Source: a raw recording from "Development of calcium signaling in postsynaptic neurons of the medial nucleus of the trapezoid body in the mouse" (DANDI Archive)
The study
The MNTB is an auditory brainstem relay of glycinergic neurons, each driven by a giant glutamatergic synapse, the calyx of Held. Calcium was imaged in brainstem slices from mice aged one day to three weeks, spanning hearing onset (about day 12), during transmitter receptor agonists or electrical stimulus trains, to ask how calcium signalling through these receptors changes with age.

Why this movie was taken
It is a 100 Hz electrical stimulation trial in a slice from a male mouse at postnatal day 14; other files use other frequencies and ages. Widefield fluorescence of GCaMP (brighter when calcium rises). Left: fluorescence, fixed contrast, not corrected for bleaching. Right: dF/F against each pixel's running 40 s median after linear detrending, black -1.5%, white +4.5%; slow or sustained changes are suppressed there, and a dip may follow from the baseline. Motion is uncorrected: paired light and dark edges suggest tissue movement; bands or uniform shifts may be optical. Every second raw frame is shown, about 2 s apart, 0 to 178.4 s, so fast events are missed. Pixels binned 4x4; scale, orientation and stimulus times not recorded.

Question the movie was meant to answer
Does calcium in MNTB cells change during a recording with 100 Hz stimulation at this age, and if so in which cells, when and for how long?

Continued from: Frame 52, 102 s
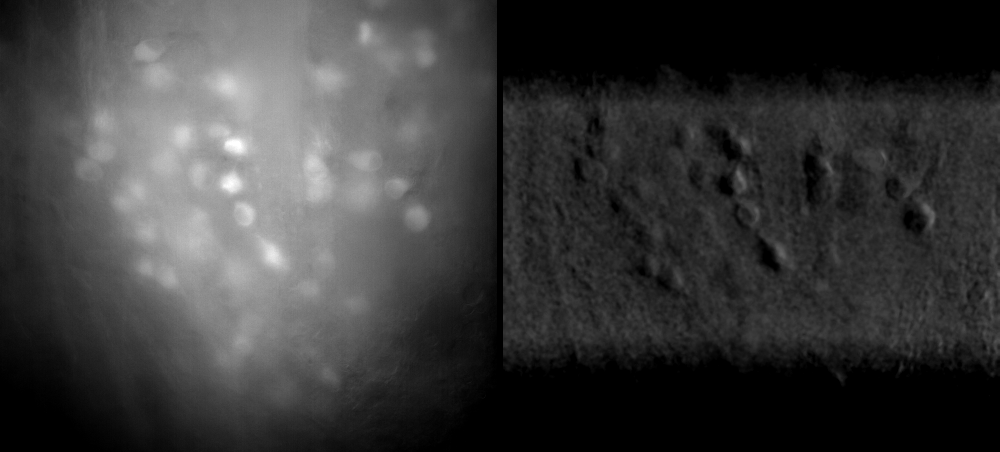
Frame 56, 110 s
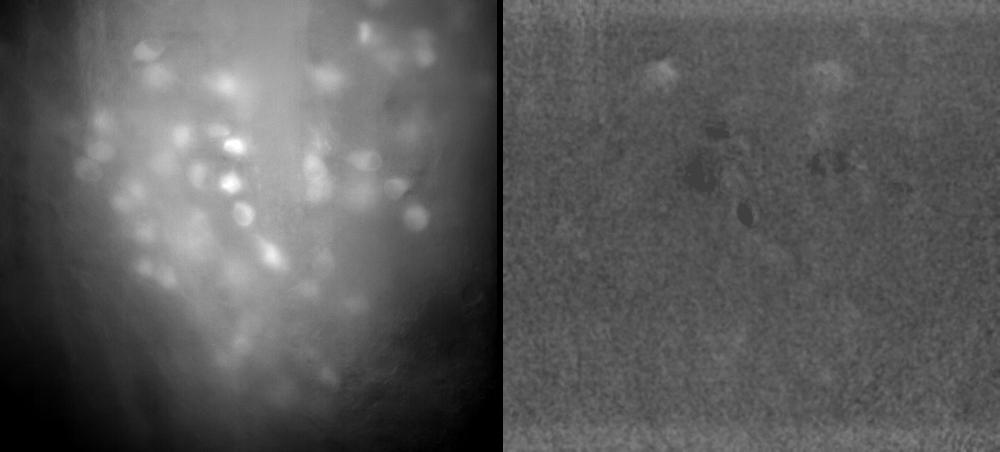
More MNTB neurons are raising their calcium slowly, including one of two blurred somata that stand out near the top of the cluster. The one across the midline has brightened by about half a percent since 102 s and is still climbing. The other, beside a sharper oval soma, looks equally light but is no brighter against its surroundings than it was ten seconds ago, so its signal reflects a shifting baseline rather than calcium entry. Neither is a repeat of the sharp rise near 80 s, and neither earlier responder brightens sharply again.

The shared dark and light flanks strengthen through about 106 s, ease at 108 s and almost vanish by 110 s, so the slice has slid and returned.

At 110 s several somata, including the ring-shaped one, hold sharp, noise-free patches at exactly zero change while the surrounding tissue brightens optically. A cell reads exactly zero when its present brightness is the middle value of its own 40 s window, as happens in a neuron climbing steadily. The ring-shaped soma and its dim neighbour have each gained about 1% since 102 s, so these patches mark slow risers, not clipping and not calcium loss.

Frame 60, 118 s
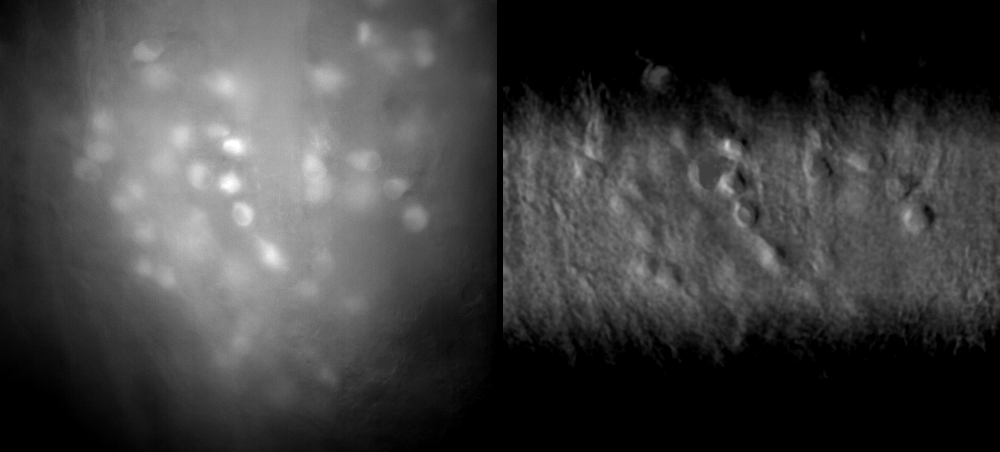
Slow calcium rises continue in single MNTB neurons as the slice slides again, and one blurred soma begins to lose its signal. From 112 s the elongated neuron, the lower central soma and the rounded edge cell regain light and dark flanks in one shared orientation. Fibre-like relief in the neuropil appears alongside them, as whole-tissue movement predicts.

Under that relief the ring-shaped soma gains about 1% between 110 and 118 s and its dim neighbour about 2%, the faster of the two. The flat patch there is a steadily climbing cell passing through the middle of its own baseline window, so it does not mean silence.

Of the two blurred upper somata noted at 110 s, the one across the midline is still brightening slowly. The first looks light at 114 to 118 s, yet its fluorescence has been level and now drops slightly at 118 s, so its apparent elevation is not calcium entry. The sharper oval soma touching it gains a little in the same frame. Neither of the neurons that responded near 80 s shows a second sharp rise.

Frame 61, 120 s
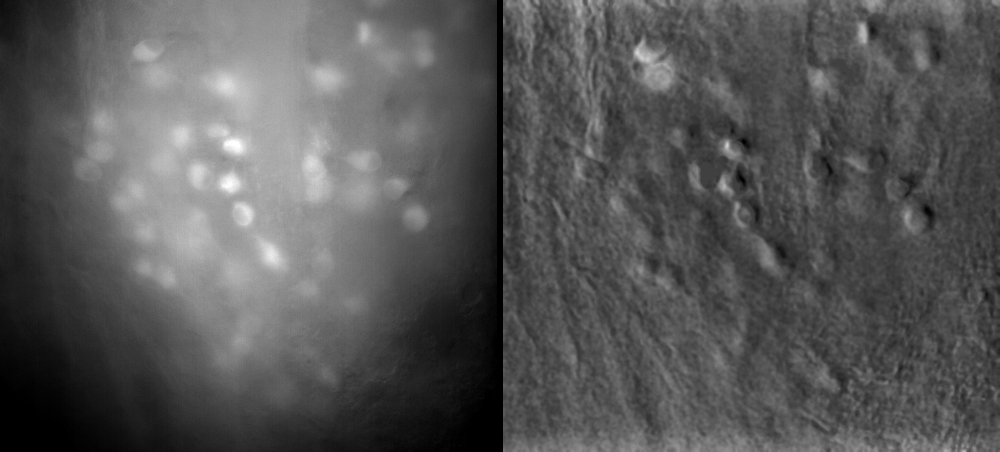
Two touching MNTB somata near the top of the cluster change together at 120 s. The sharper oval soma brightens across its whole body by about 1% in 2 s, while the blurred soma against it loses nearly 1% and keeps fading. Tissue position hardly changes between these frames, so the bright crescent on the oval soma is a rapid calcium rise in that cell rather than a movement edge. The blurred soma still looks light only because its running baseline has fallen below it.

Opposite changes in neighbours suggest a local event. If the blurred cell's membrane is failing, leaked potassium or glutamate could briefly excite the cell touching it; that link is a guess, and spontaneous firing in the oval soma would look the same.

The elongated neuron and the rounded edge cell keep the light and dark flanks they had at 118 s, and fibre-like relief reappears across the outer tissue as the optical darkening lifts. The ring-shaped soma and its dim neighbour continue their slow climb. The small soma that responded near 80 s looks slightly dark with a light edge, which fits displacement better than renewed calcium entry.

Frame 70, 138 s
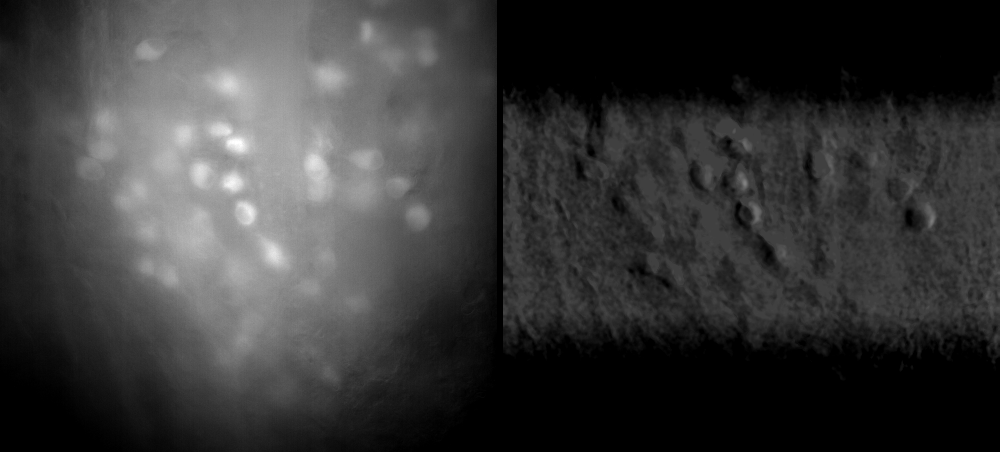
One MNTB soma loses its GCaMP signal altogether. The first blurred upper soma fades from 120 s, is faint by 126 s and cannot be told from the haze by about 134 s, while the oval soma touching it stays sharp. A focus change or sliding would have altered both, so the cell itself has gone dim. Falling calcium should still leave the resting glow of the sensor, so loss of sensor through a ruptured membrane is the likelier cause; vanished fluorescence has been used to score neuronal death in other preparations [PMC12034461]. The oval soma's brief rise peaks at 120 s and is mostly over by 126 s.

Other neurons brighten. The dim soma beside the ring-shaped one gains nearly 2% and levels off, the ring-shaped soma gains about 2%, and a soma just above the central pair rises quickly. Flat, noise-free patches mark such steadily changing cells; a sudden calcium jump would still show in them.

Meanwhile the slice slides back through its usual position and out the other side: flanks fade together by 132 s and return swapped by 136 to 138 s. That is movement of the whole tissue. The outer darkening at 126 and 138 s is optical.

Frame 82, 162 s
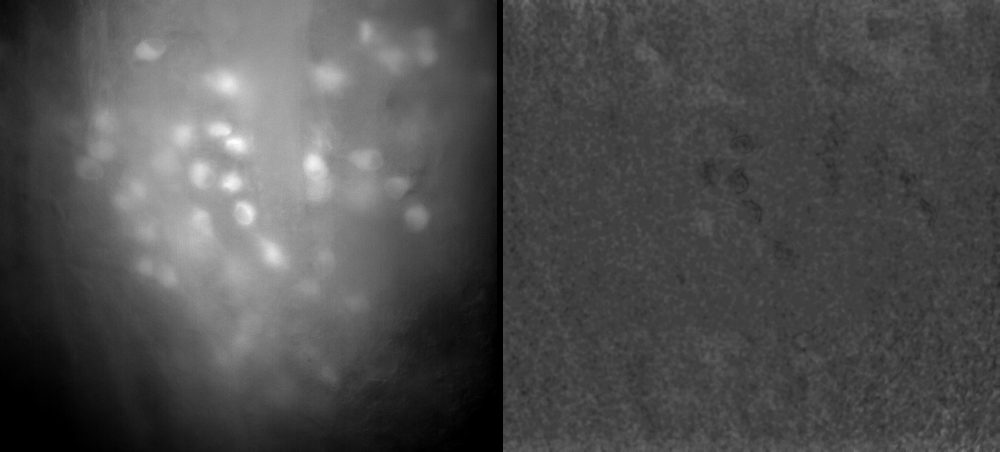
Slow, cell-by-cell calcium rises continue while the slice swings part of the way back. A blurred soma just below the central group has been gaining brightness since about 140 s and is roughly 3% up by 162 s; its neighbours do not follow, so a focus change explains it poorly. A blurred group across the midline, near the top, steps up by about half a percent at 150 s and keeps that gain, although its running-baseline signal fades by 154 s. The soma beside the midline also climbs. The soma at the top of the cluster, which responded near 80 s, brightens slowly until about 158 s by more than it gained then, but over tens of seconds instead of two, so this is not a second train response.

Other neurons go the opposite way. The two central somata, among the early risers, have lost about 1% since 140 s, as if their calcium were slowly being cleared, although bleaching or a small focus shift could contribute. The blurred soma that vanished does not return.

The swapped flanks on the elongated neuron and rounded edge cell peak near 142 to 144 s and are almost gone by 158 s, one movement of the whole tissue.

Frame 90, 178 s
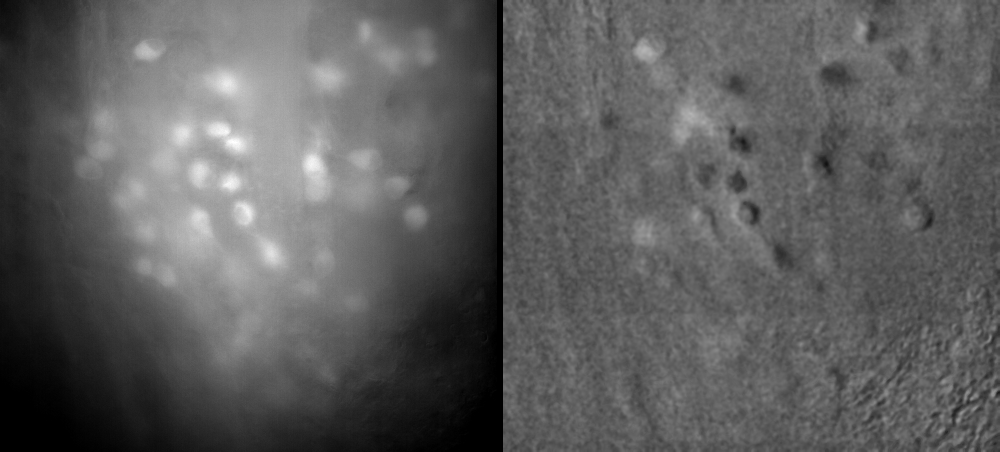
The MNTB neurons end the recording without a second sharp response, but with calcium still shifting slowly in single cells. From 164 to 178 s the oval soma that flared briefly at 120 s brightens by about 2%, a blurred patch near the top gains about 1%, and the soma noted at 162 s climbs further and levels off; its late light and dark edge is added movement, not the source of its rise. The central somata, ring-shaped soma and elongated neuron sink by about 1% over the same time. Because several decline together, a small shift in depth, uneven bleaching or a baseline with no later frames may share in it, but slow clearance after a long elevation fits too. The bands at 168 and 176 s are optical.

Overall, two neurons rose sharply at 80 to 82 s, one falling mostly within 2 s of its peak and the other over about 20 s. Separately, about fifteen somata brightened slowly at different times, often by more than the sharp rises, and one lost its signal. The sharp pair may be the response to the 100 Hz train; the staggered rises look more like calcium building up in stressed cells. Without stimulus times, both links remain inferences.

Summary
MNTB principal neurons are glycinergic cells, each normally driven by one calyx of Held. Spikes and glutamate receptors admit calcium, which buffers, pumps, exchangers and mitochondria then remove; GCaMP reports the balance. Two kinds of change appear, over repeated sliding of the slice that was largest near 48 and 144 s.

The first is sharp. Two widely separated somata brightened as whole cells within about 2 s of each other: a small rounded one, already lit at 80 s, and one at the top of the cluster, clear by 82 s. The top soma lost about two thirds of its rise between 84 and 86 s; the small one took until about 100 s.

The second is slow and mostly hidden by the running baseline. About fifteen somata brightened one after another, by roughly 2 to 8% of local fluorescence over 10 to 50 s, and stayed bright for long periods: first the elongated neuron (4 to 26 s), then a soma at the cluster's side, the small responder and the two central somata, later the ring-shaped soma and others. One blurred soma lost its signal completely from 118 to 134 s, as its neighbour flared for a few seconds. A dim soma near the centre gave a brief transient at 14 s.

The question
Calcium probably does change during this recording. A sharp rise that could answer a 100 Hz train occurred in two of several dozen visible neurons, from 80 to 82 s, lasting roughly 4 to 6 s in the top soma, apart from a faint tail, and about 20 s in the small one. Near-simultaneous onset supports the train, but stimulus times are unknown, so that remains an inference. No other soma made a comparable step then. The staggered slow rises do not look synaptic, since their onsets spread over more than two minutes and began long before 80 s. Brief responses between frames, 2 s apart, could be missed. The flat patches are cells at the middle of their own baseline window, not clipping, so they would not conceal a sudden rise.

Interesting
1. The slow rises were larger than the sharp ones and passed from cell to cell. Neighbours stayed level and the rising somata whose width was measured did not sharpen, so refocusing is an unlikely cause for most; confidence that they are real is fairly high, that they are calcium moderate. Slicing injury is a plausible cause: in neonatal cortical slices, neurons with tonically high GCaMP signal accumulate with incubation and do not respond to stimulation [PMC11232372]. Here the small soma climbed slowly and still jumped at 80 s, so a partly loaded cell may still respond. Recordings without stimulation, with a death marker and a calcium-insensitive reference dye, would test this.

2. One soma vanished while the cell touching it stayed sharp, which suggests membrane rupture and loss of sensor. A soma in another recording from the same animal also faded away, and single somata brightened lastingly in another slice of the same age, so such events are not peculiar to this trial. Confidence in the loss is high, in cell death moderate. Whether the neighbour's flare was caused by leaked potassium or glutamate is a guess; glutamate receptor block would test it.

3. The two sharp responders cleared calcium at different speeds, the slower one being the cell already brightening beforehand. Weakened extrusion or longer entry could explain both features. Confidence in the difference is fairly high, in its cause low. Timed trains of varied length, with mitochondrial uptake or store release blocked, would separate these.

